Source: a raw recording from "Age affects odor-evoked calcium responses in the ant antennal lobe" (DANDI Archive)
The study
The authors image the antennal lobe of living clonal raider ants (Ooceraea biroi) about two weeks old (nurse-like) or two months old (forager-like) during odour stimulation, and compare odour coding between the ages. Odours are five general odorants and two alarm pheromones, at 3% or 48% in paraffin oil; the solvent is also given.

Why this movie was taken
It is one of many ant-and-odour trials, not chosen for what it shows. A 61-day-old worker (line B; ie1-DsRed, ObirOrco-QF2, 15xQUAS-GCaMP6s) gets 3% 3-hexanone, a general odorant, triggered from 2.4 to 7.4 s. GCaMP6s reports calcium in Orco-positive olfactory sensory axons in glomeruli of the right antennal lobe; up is lateral, right anterior. Two-photon; 40 volumes, 1.21 s apart, 0 to 47.18 s; 0.385 µm per pixel. Top: mean of 4 planes 25-70 µm deep; bottom: 4 planes 85-130 µm deep, with separate contrast. Left: fluorescence. Right: dF/F against the first 3 volumes (dark grey none, brighter a rise, black a fall). Only 8 of 33 planes are used, so some glomeruli are missed. Planes are aligned in x and y only: depth shifts can cause flicker or mottling, and bleaching slow dimming.

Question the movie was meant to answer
Does calcium in the sensory axons change around the odour pulse in this older ant, and if so where, when and for how long?

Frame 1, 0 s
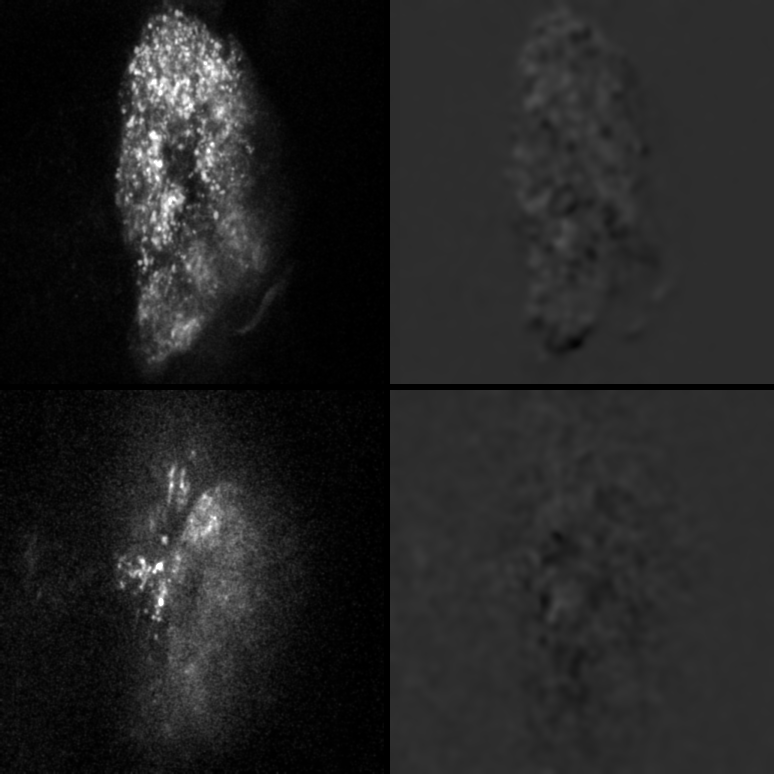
The labelled cells are olfactory sensory neurons, whose bodies sit in the antenna and whose axons end in the antennal lobe, the brain's first odour relay. In insects generally, each such neuron pairs one tuning receptor with Orco to form an odour-gated cation channel, and axons sharing a receptor converge on one glomerulus. This species has roughly 500 glomeruli. Spikes reaching the terminals open calcium channels, driving transmitter release onto projection neurons and local interneurons, which are unlabelled here. GCaMP6s therefore reports sensory input, perhaps already shaped by presynaptic inhibition, and it decays over a second or more. The trial asks which glomeruli 3-hexanone recruits in a forager-aged worker.

The lobe is now at rest, 2.4 s before the trigger. Its shallow part is packed with speckled terminals, probably boutons and fine axon branches, with dimmer gaps that may be glomerular borders or unlabelled neuropil. Deeper, Orco axons form bright clusters and short strands toward the posterior side, beside a hazier anterior mass blurred by scattering. The dF/F shows only fine mottling and a small dip at the medial tip, with no glomerulus-shaped rise. Because this volume helps define the baseline, that flatness is partly built in; resting brightness reflects indicator amount as well as calcium.

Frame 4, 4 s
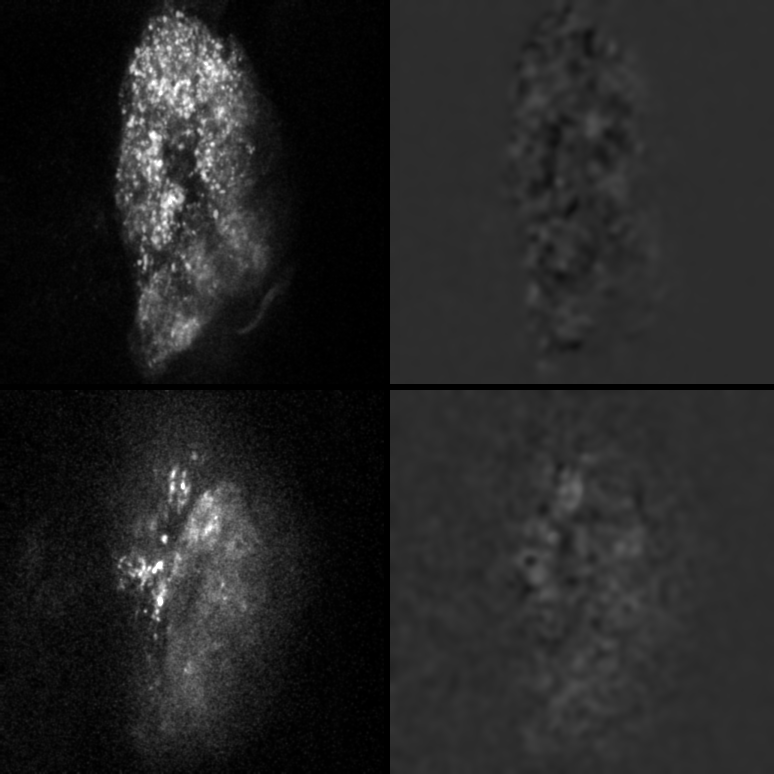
About 1.2 s after the trigger, the sensory axons show at most a doubtful start of an odour response. A faint patch in the lateral part of the anterior mass has risen by roughly 13%, about three times its surroundings, which could be the first receptor-driven calcium. The deep terminals also brighten weakly in many other places: the lateral strands, which rise as much, the posterior cluster and scattered parts of the anterior mass. Recruitment of a few receptor types should light compact glomeruli, although weak input to many is possible, since general odorants at a few percent can activate several receptors.

A small shift in depth explains the wider pattern at least as well. The posterior cluster shows rises directly beside dips, the anterior mass has become grainier as if different boutons entered the planes, and the shallow terminals read mostly slightly dark. The lateral strands had also dipped before the trigger, so that patch is not steady at rest. Odour may still be travelling to the antenna, and GCaMP6s takes time to rise. A real response should persist in the same glomeruli in the next volumes.

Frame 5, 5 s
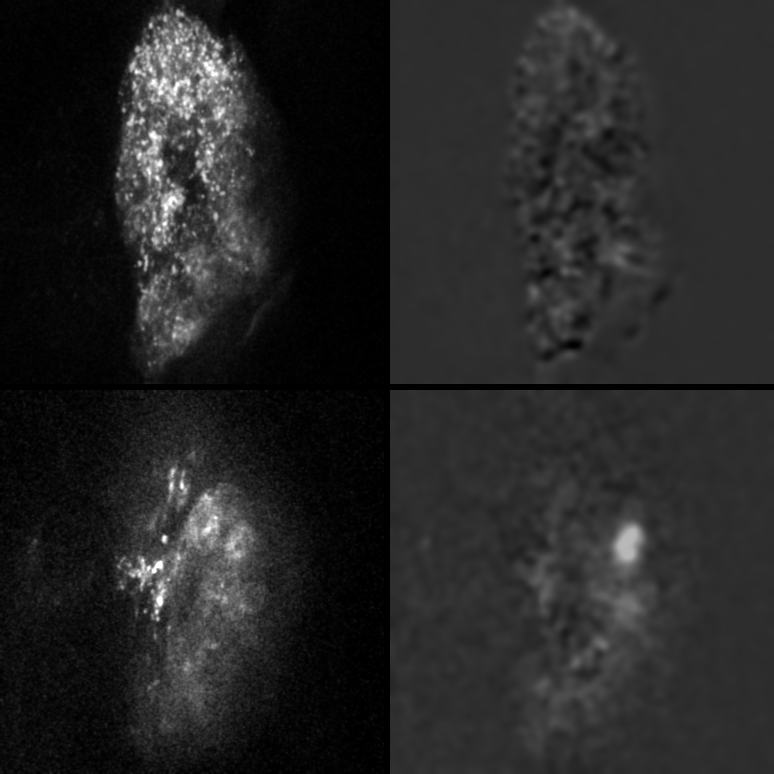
Sensory axons in one deep glomerulus, or perhaps two touching ones, now respond to the odour. A compact, slightly notched patch in the lateral part of the anterior mass rises by about 60% some 2.4 s after the trigger, and its terminals now stand out in the raw fluorescence. A depth shift is an unlikely cause, because the neighbouring terminals barely change. Probably neurons sharing a receptor sensitive to 3-hexanone are firing together, and calcium entering their terminals would drive release onto the unlabelled projection neurons.

A weaker, hazier rise lies just medial to it, possibly a second glomerulus or out-of-focus light from one outside the averaged planes. The shallow terminals stay mottled, with only a faint anterior streak.

The lateral strands have lost about half of their rise, supporting movement there at 4 s, whereas the faint patch seen then in the anterior mass lay where this glomerulus now responds and was probably its onset.

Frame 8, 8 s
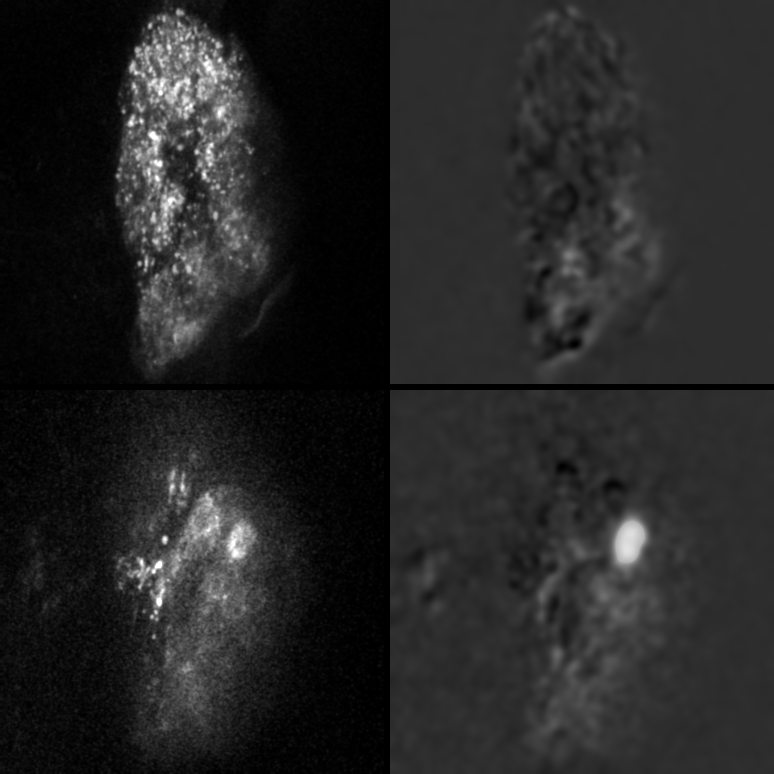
Sensory axons in the lateral-anterior glomerulus keep gaining calcium through the rest of the pulse and for about a second beyond the trigger's end. Their rise slows but continues, from about 90% at 6 s to 110% at 7 s and 120% at 8.5 s. Sustained receptor firing probably keeps calcium entering the terminals faster than it is cleared, but slow GCaMP6s kinetics and odour lingering at the antenna could also carry the signal past the pulse, so this does not rule out receptor adaptation.

The responding patch fills out and its notch becomes shallower while it stays in place, which favours one unevenly activated glomerulus over two touching ones. Its terminals now outshine their lateral neighbour, which shows no matching rise, so recruitment is selective among the deep glomeruli sampled. The medial haze waxes and wanes, so input there remains unproven.

A weaker second input probably reaches the shallow lobe. A compact patch in its medial third, about the size of a glomerulus, climbs to roughly 30% by 7 s and holds in place while its surroundings change by only a few percent. The rises nearer the medial tip sit beside dips, and new dark crescents near the deep lateral strands suggest a fresh tissue shift, so those look like displacement.

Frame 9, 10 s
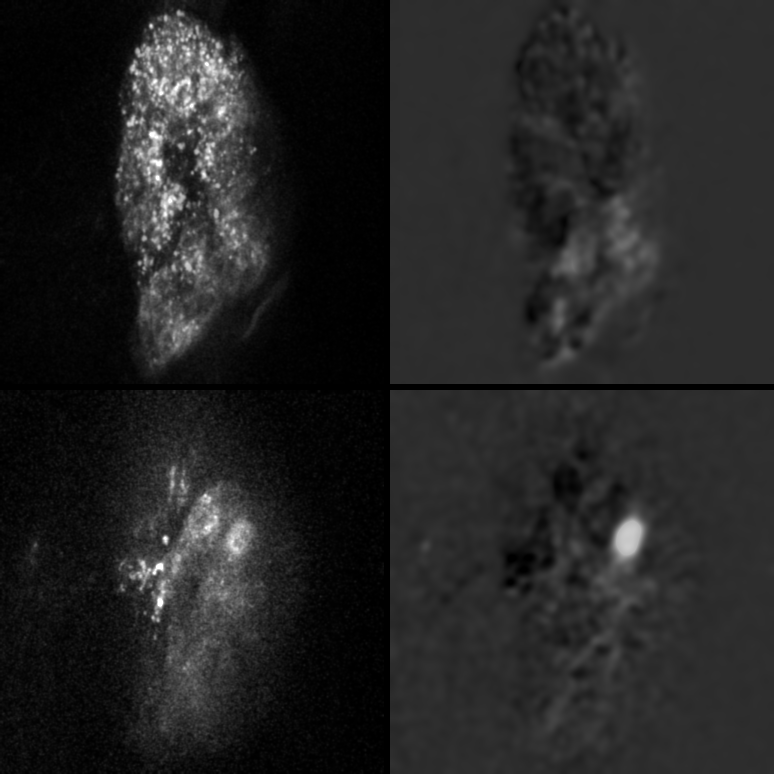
Sensory axons in the lateral-anterior glomerulus lose nearly a third of their calcium signal in one volume, from about 120% to 85%, some 2.3 s after the trigger ended. Recovery has probably begun: falling receptor drive would let pumps and exchangers clear calcium from the terminals, with slow GCaMP6s release stretching the decay. The responding patch also narrows, losing its medial end and its notch.

Part of so abrupt a drop is probably tissue movement. The deep posterior axon cluster and lateral strands darken together, and the anterior haze fades. Presynaptic inhibition could also lower calcium in those axons, but the earlier rises and dips there favour movement. The glomerulus now shows a brighter rim around a dimmer core, as does its lateral neighbour; in honeybees, receptor axons branch mainly in the outer part of each glomerulus (PMC4148592).

The compact shallow patch keeps its weaker rise, at about 27%, which supports a second input there. Other shallow terminals brighten in diffuse medial and anterior patches while lateral ones dim, and that paired pattern fits displacement.

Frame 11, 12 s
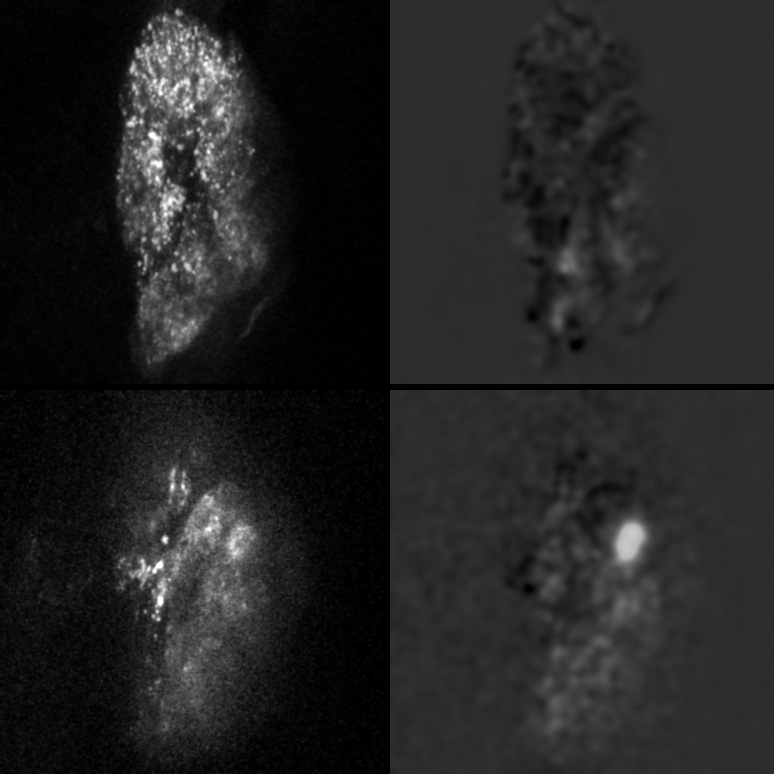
Sensory axons in the lateral-anterior glomerulus are recovering slowly: nearly 5 s after the trigger ended their calcium signal is still about 83%, some two thirds of its level at 8.5 s. It rebounds to about 96% at 11 s before falling again, so part of the drop at 10 s was tissue movement. GCaMP6s decay alone would probably have removed more of the signal by now, so odour lingering around the antenna or continued receptor firing is likely, though slow calcium clearance from the terminals could contribute.

The patch regains its medial extension and shallow notch while the terminals blur, and the deep posterior cluster and lateral strands lose much of their dip, which fits movement better than lasting presynaptic inhibition.

A weak rise spreads through the medial part of the anterior mass at 11 s and persists at 12 s, but without a stable glomerular outline. Weak late input is possible, as is a depth shift. The compact shallow patch keeps a steady rise of about 25%, while the other shallow terminals show only mixed rises and dips.

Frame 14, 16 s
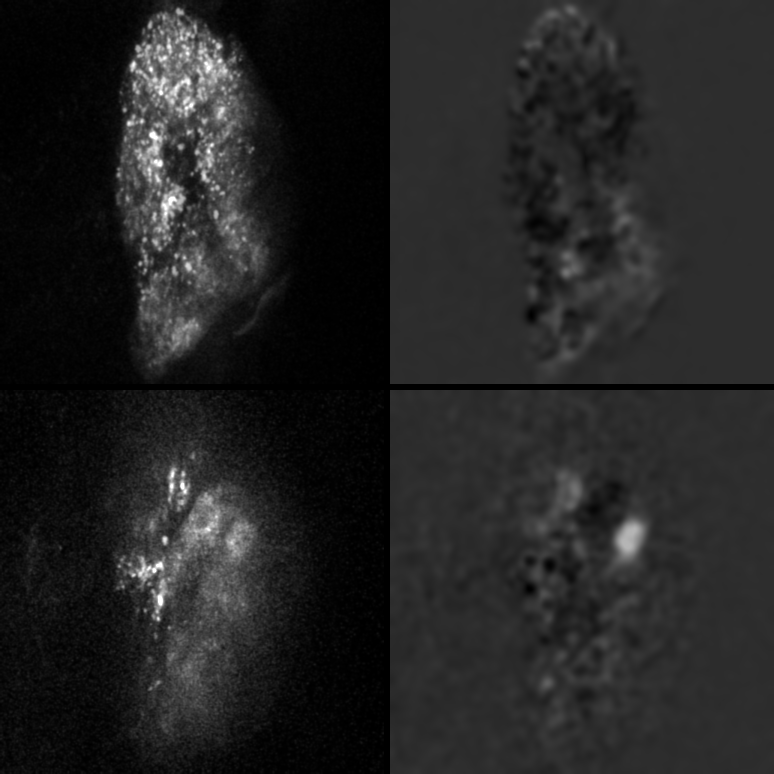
Sensory axons in the lateral-anterior glomerulus continue to recover. Their calcium signal falls from about 77% at 13 s to 68% and then 52%, less than half of its highest level, some 8 s after the trigger ended. The responding patch shrinks and its terminals stand out less in the raw fluorescence. As receptor drive fades, calcium clearance should overtake entry and release onto projection neurons should decline. So slow a decline points to lingering odour or persistent firing more than to GCaMP6s kinetics alone. Tissue movement may exaggerate the last step, because the deep lateral strands switch from dip to rise at 16 s.

The weak medial rise in the deep anterior mass fades without forming a glomerulus, so it adds little evidence for a further input. A dip persists over the lateral neighbour; presynaptic inhibition by local neurons is conceivable, but its changing outline and the strands' shift make movement at least as likely. The compact shallow patch holds a rise of 20-30% in the same place, as a weakly driven glomerulus would.

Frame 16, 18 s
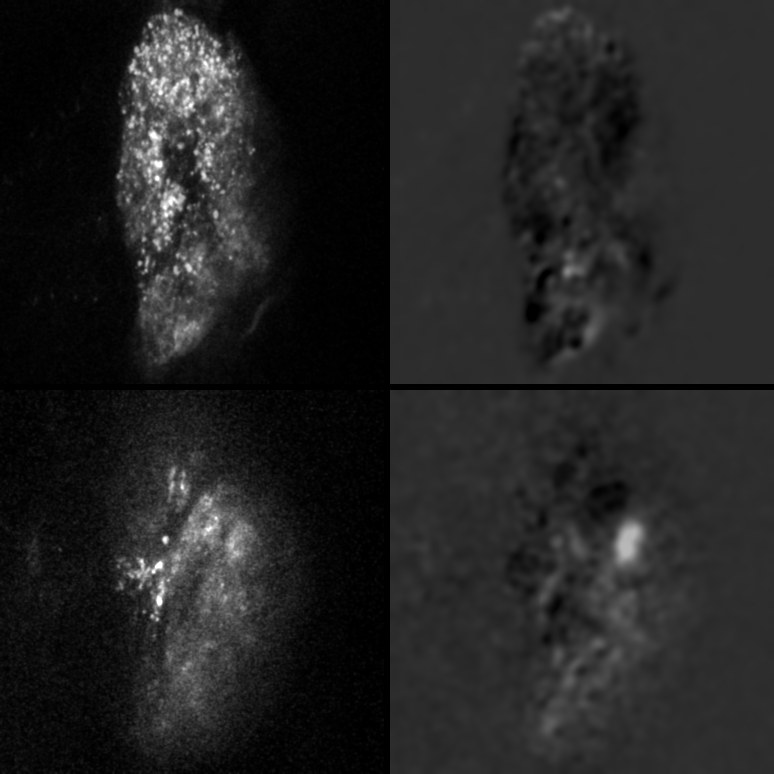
Sensory axons in the lateral-anterior glomerulus keep raised calcium more than 10 s after the trigger ended. Their rise reads about 50% at 17 s and 57% at 18 s, so recovery seems to pause, but the pause is probably movement laid over a continuing decline. The tissue again resembles its state at 12 s: the responding patch lengthens medially and regains its notch, the deep lateral strands blur and dip, and a diffuse rise returns in the medial anterior mass. Between those two similar states the glomerulus has dropped from about 83% to 57%. A decline this slow suggests that some odour drive or receptor firing continues, with slow calcium clearance perhaps adding to it.

The return of the medial rise with the same tissue state suggests that it largely follows depth. The compact shallow patch weakens to about 17%, in parallel with the deep glomerulus, which favours a second, weaker odour input. Other shallow terminals show only dips beside rises, strongest near the medial tip.

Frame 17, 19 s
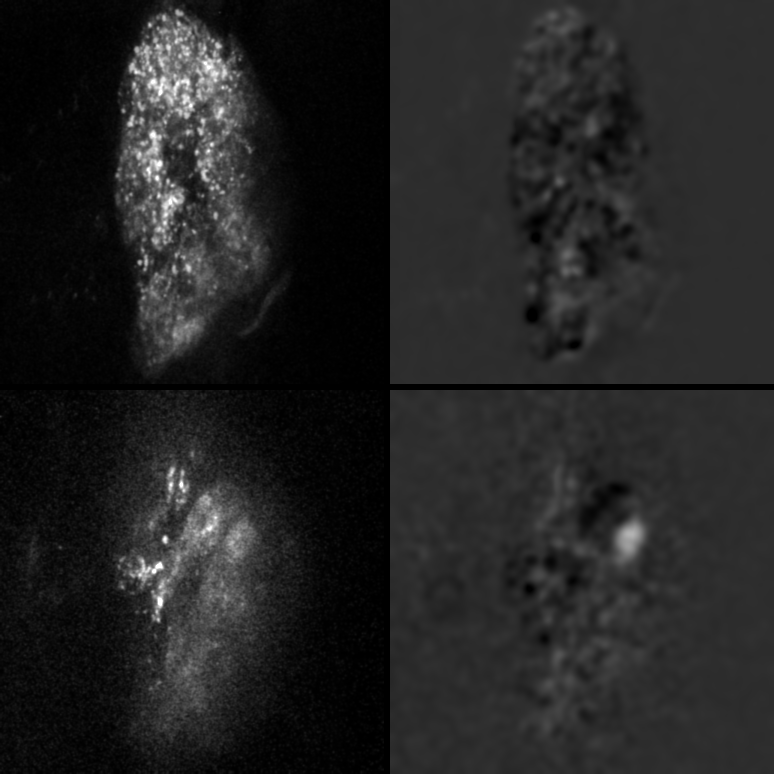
Sensory axons in the lateral-anterior glomerulus still hold raised calcium, now about 44%, some 12 s after the trigger ended, and their recovery continues. The responding patch loses its medial end and notch as the tissue probably shifts in depth again: the deep lateral strands sharpen and go from dip to faint rise, while the diffuse medial rise breaks into weak mottling. The drop of about a fifth since 18 s is therefore not all calcium clearance. Yet the tissue is close to its state at 16 s, when the rise was about 52%, so a slow decline shows through the two alternating appearances.

The lateral neighbour's terminals show a brighter rim around a dimmer core, and its dip redraws as a crescent along the side away from the responding glomerulus. A reshaped edge fits movement better than presynaptic inhibition of the whole glomerulus, though it does not exclude it. In the shallow lobe the compact patch keeps its rise of about 17% while the surrounding mottling changes, so it remains the only probable second site.

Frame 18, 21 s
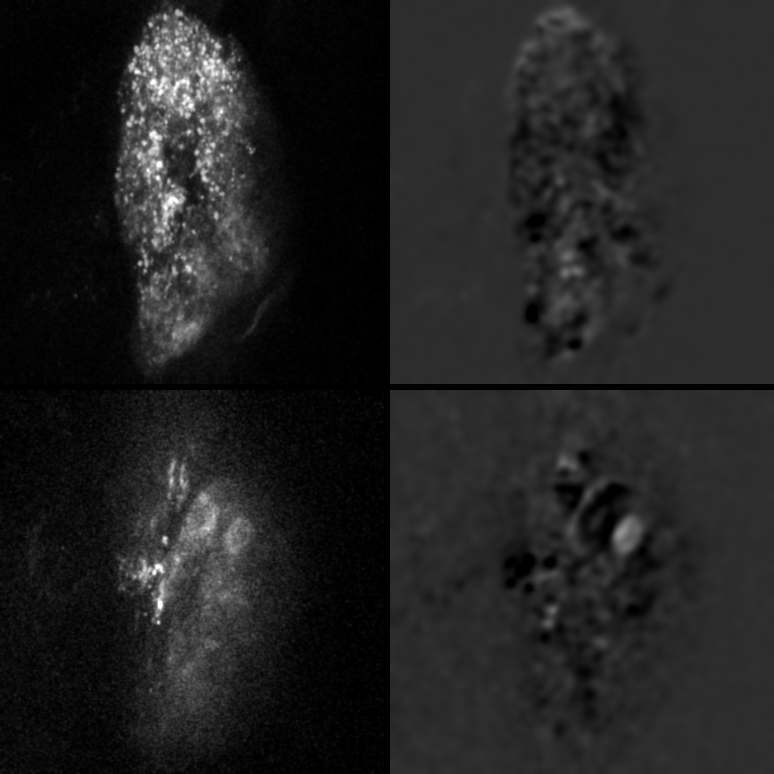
Sensory axons in the lateral-anterior glomerulus still carry raised calcium about 13 s after the trigger ended. Their rise is clearly weaker than at 19 s, but the largest tissue shift so far makes it impossible to say how much of that loss is calcium clearance.

The responding glomerulus and its lateral neighbour now both appear as rings of terminals around dim cores, so the sampled planes probably cut them at a new level. The responding patch becomes a smooth oval, strongest along its posterior edge. An arc of rise borders a deep dip in the neighbour, and the posterior axon cluster and lateral strands show strong dips close to small rises. Paired rises and dips along existing outlines fit displaced terminals better than new odour input or presynaptic inhibition.

That the rise survives this shift strengthens the case for a real, long-lasting response. The compact shallow patch also keeps its weak rise of nearly 20%, while the rest of the shallow lobe stays mottled.

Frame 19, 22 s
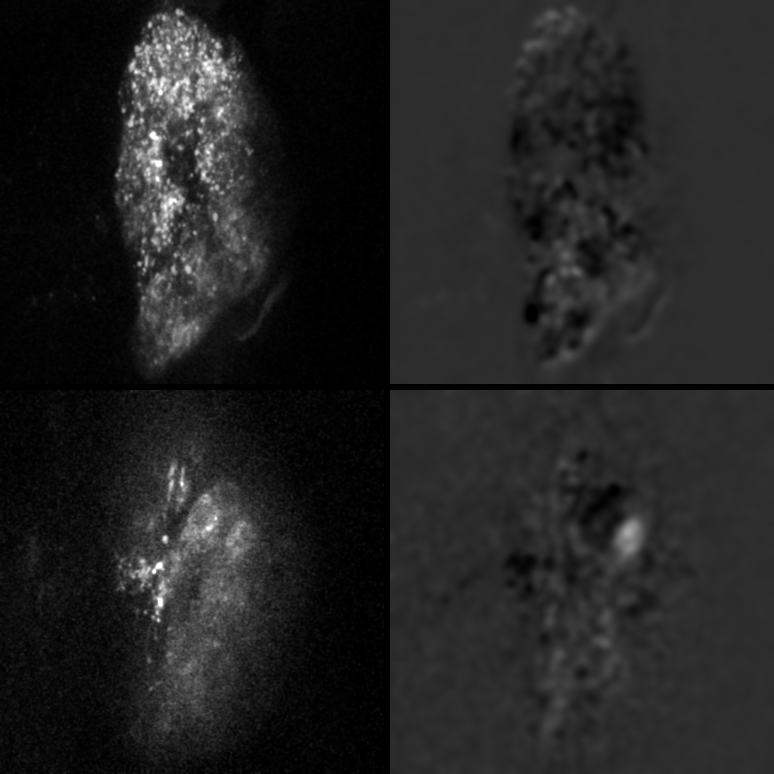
Sensory axons in the lateral-anterior glomerulus still hold raised calcium about 14 s after the trigger ended. Their rise recovers from about 20% at 21 s to 36%, so most of the weakening I noted there was probably tissue movement, while the remaining gap from 44% at 19 s fits continued calcium clearance. A second burst of receptor firing could also lift it, but the surroundings change at the same time: the ring-like outlines of this glomerulus and its lateral neighbour soften, the paired rises and dips around the lateral strands and posterior cluster fade, and a diffuse rise returns in the medial anterior mass. The responding patch also lengthens medially again, and its peak moves off the posterior edge, all consistent with the tissue returning toward its earlier depth.

The neighbour's dip becomes shallower and loses much of its bordering arc, which again fits displaced terminals better than steady presynaptic inhibition. The compact shallow patch fades to about 12%. Other shallow terminals show broader dips and a rise along the anterior-medial border, where a fine strand outside the lobe shifts too, so no new glomerulus is recruited there.

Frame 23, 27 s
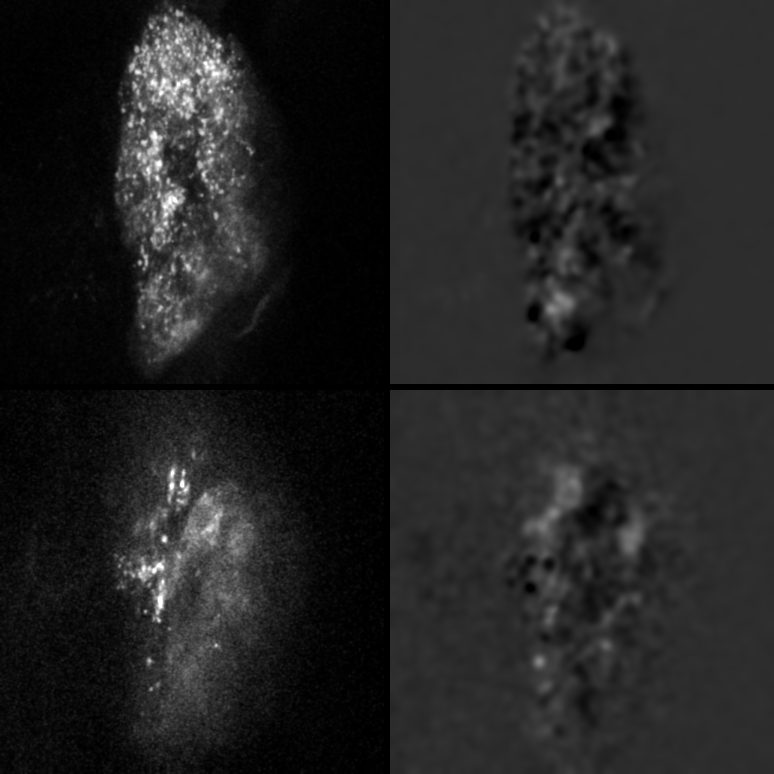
Sensory axons in the lateral-anterior glomerulus keep recovering smoothly. Their calcium signal declines from about 33% at 23 s to 27%, 22% and 19% over the next three volumes. By about 19 s after the trigger ended, only about a sixth of the highest rise remains, and the terminals barely stand out from the anterior haze. These steps continue the decline of the preceding volumes at a similar proportional rate, so odour drive or receptor firing is probably fading gradually while clearance outpaces calcium entry; bleaching alone would be too gradual.

Tissue movement still blurs single steps. At 27 s the deep lateral strands sharpen and brighten, with a chain of rises running toward the posterior cluster, while dips persist in that cluster and new puncta appear medially. This pattern follows axon strands rather than filling a glomerulus, so a depth shift is likelier than late odour input. The patch also narrows and its outline changes.

The compact shallow patch has sunk to about 10% and can hardly be told from the mottling. Shallow terminals nearer the medial tip gain a rise wedged between strong dips, more like displacement than recruitment.

